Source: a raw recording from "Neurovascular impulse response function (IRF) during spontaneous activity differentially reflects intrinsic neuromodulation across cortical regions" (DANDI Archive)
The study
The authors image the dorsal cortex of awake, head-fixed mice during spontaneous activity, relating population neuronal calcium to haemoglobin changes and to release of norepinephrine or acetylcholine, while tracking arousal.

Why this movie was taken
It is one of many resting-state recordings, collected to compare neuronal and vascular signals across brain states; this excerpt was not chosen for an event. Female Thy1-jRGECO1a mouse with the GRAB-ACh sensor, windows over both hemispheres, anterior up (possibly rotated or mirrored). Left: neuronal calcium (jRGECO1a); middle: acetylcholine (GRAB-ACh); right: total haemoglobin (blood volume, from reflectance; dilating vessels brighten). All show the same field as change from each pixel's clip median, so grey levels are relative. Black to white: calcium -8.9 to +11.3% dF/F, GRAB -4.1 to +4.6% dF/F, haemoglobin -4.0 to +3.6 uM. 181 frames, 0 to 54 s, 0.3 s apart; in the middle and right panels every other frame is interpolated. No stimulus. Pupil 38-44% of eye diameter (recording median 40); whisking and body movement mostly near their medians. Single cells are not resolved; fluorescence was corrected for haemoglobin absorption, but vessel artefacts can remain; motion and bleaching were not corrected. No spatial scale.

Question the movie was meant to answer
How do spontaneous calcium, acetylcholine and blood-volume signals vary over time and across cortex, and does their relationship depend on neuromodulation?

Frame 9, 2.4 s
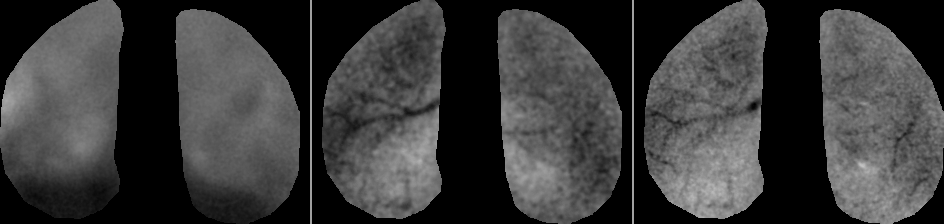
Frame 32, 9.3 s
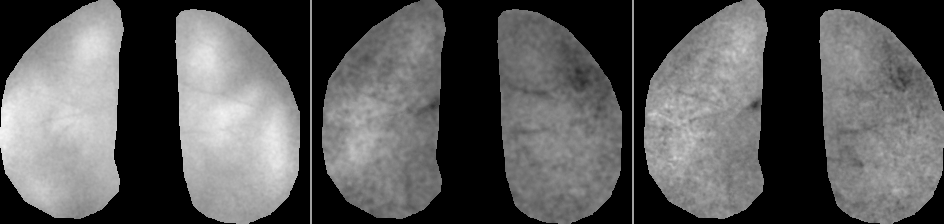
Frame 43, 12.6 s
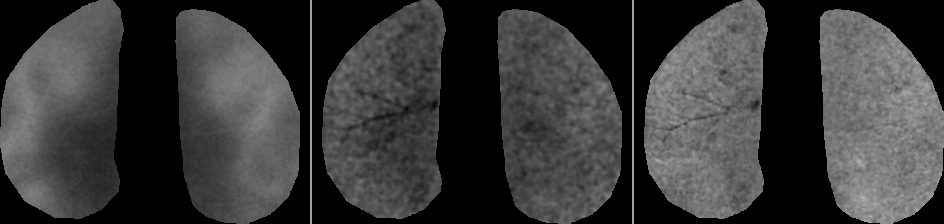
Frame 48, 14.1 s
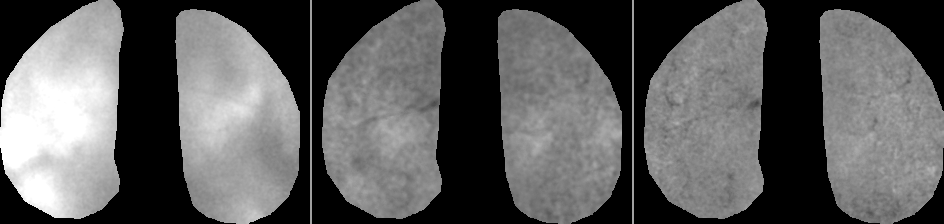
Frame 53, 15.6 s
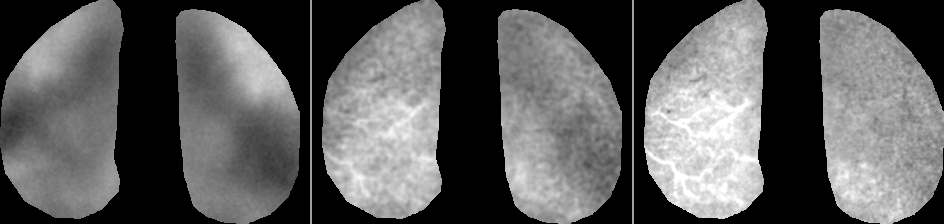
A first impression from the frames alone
One anterolateral vessel branch moves against the rest of the vascular bed. At 7.5 s this Y-shaped branch is clearly bright while nearly all other vessels are in the low-volume state. By 9.0 to 9.3 s the same spot is a dark patch while the rest of cortex refills. The spot is also selectively dark at 21.6 and 50.7 s, and bright at 31.8 to 32.4 s while neighbouring territory empties. The notes treat the 4 to 8 s interval as broad constriction and do not mention this branch. By eye, neurons beneath it were active at 6.0 s and quiet at 7.5 s, so a delay of about 1.5 s could explain both signs. It may be a middle cerebral artery branch with strong local control, or a segment with its own vasomotion.

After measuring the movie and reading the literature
One artery branch briefly fills while cortex empties
Once in this 54 s clip, while blood volume was low over most of a resting mouse's cortex, one surface vessel branch near the front outer edge swelled for about two seconds shortly after the nerve cells around it had been unusually active.

Early in this resting recording, blood volume is low over most of the dorsal cortex, yet one forked surface vessel near the right anterolateral edge brightens for about two seconds. The event is real. At 7.2 s the vessel stands at +1.1 uM, neighbouring tissue at +0.3 and the whole cortex at -1.6. The brightening has a single-humped cross-section, unlike a shifted edge, exceeds the same outline at 150 other positions and is present in the samples that were not interpolated. Zero is each pixel's own median, so signs are relative, but that cannot make a transient.

The wider claim, that this branch moves against the rest of the vascular bed, fails. It follows its own tissue almost perfectly (r 0.97) and global volume fairly well (r 0.69). The later dark spot is a patch of tissue rather than the branch, that at 50.7 s is not selective, and the 31 s brightening falls on a global peak. One clear opposition remains in this clip.

Several results limit the explanation. Local calcium does not account for the vessel's excess over its tissue in either movie of this mouse, and over the whole clip predicts the vessel no better than global calcium does. In a second recording the branch again outshone its tissue, at 45-47 s, but was not opposed to the global signal, and the preceding calcium did not match.

For the territory as a whole, the first reader's delay idea does better. Neurons around the vessel were active at 5.4-6.6 s and quiet by 7-8 s. A local calcium model that never saw this stretch predicts the rise; a global one predicts a fall. The map of blood-volume change matches calcium at 5.4-6.3 s better than at any other time in the clip. Relative to global, local calcium leads the vessel signal in both movies, and bursts were followed by a relative rise in 5 of 5 and 3 of 4 cases. My inference is that this patch followed its own neurons while the rest of cortex was in a trough. That the vessel is an artery, and that neurons caused the rise, are untested; conducted dilation or wall tone may add the excess.

Opposing single branches were also seen in two of three other mice, by eye and a loosened detector. PMC12361817 already describes neighbouring arterioles acting independently, and PMC4922613 separates local from global haemodynamics. The source abstract reports region-dependent coupling but no vessel; its full text could not be found. This is one clean example of known behaviour, with a small vessel-specific part unexplained.

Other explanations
(a) Branch-specific wall tone, vasomotion or conducted dilation from outside the field (about 20% as main cause; a live candidate for the roughly 0.7-1 uM excess). For: the excess is unrelated to local calcium in 2 of 2 movies; in both brightenings the lateral part is first or strongest; the second came over low calcium. Against: core follows its tissue (r 0.97, 0.93) and the whole territory departs from global at 6-8 s. Untested: rhythm, since two brightenings in 108 s cannot show one. 
(b) Motion or vessel-edge shift (below 3%): one-humped profile, body movement at median (metadata). No registration test was run. Some opposite-sign segments in rec_16137745 at 47.4 s do look like moved vein edges. 
(c) Processing (below 3%): about 0.16% of pixels saturate at each end; subtracting each pixel's median sets the zero, so absolute sign is relative, but cannot create a transient or the vessel-versus-tissue difference; non-interpolated samples show it. Choice of a 54 s excerpt limits how often it can be said to occur. 
(d) Passive redistribution of blood from the constricting bed (about 5%): untested; the mirror site stayed at about -0.9 uM, with a smaller calcium rise before.

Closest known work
Nearest opened: PMC12361817 (passages), awake mouse laser speckle. Its introduction, citing earlier work, says cerebral vasomotion is transient and patchy and that neighbouring arterioles may oscillate independently or in opposite directions. Same: single pial branches out of step with the bed. Differs: flow, 0.05-0.25 Hz rhythm, no calcium alongside in the passages read. Left as new: only one example with calcium recorded at the same place. 
PMC4922613 (passages): awake mouse haemodynamics split into a larger global and a smaller local part; vessels fitted differently from nearby pixels. Differs: visual stimulus, no branch events. 
PMC7481125 (passages): evoked dilation travels up pial arteries at about 1.15 mm/s in awake mice. Differs: evoked, diameter measured. 
PMC8270975 and PMC11023696 (titles and openings only): coupling along vascular arbors; entrained vasomotion.

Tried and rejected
Two vessel-segment detectors missed the visible branch in the main movie, so their counts were discarded. A third, loosened until it found it, gives descriptive counts only: segments opposite in sign to strong global phases were 5 of 65 (main), 4 of 34 (rec_16137732), 27 of 85 (rec_16137730), 29 of 103 (rec_16137745, some motion-like), 23 of 46 (rec_16137875, mostly one edge location). Spread along the branch: 0.6 s haemoglobin sampling is too coarse for a speed. Acetylcholine was not used as a cause: the branch itself shows in that panel at frame 26, suggesting residual haemoglobin contamination. My first draft treated the second movie's brightening as a repeat of the opposition; a check does not support that and it is withdrawn.

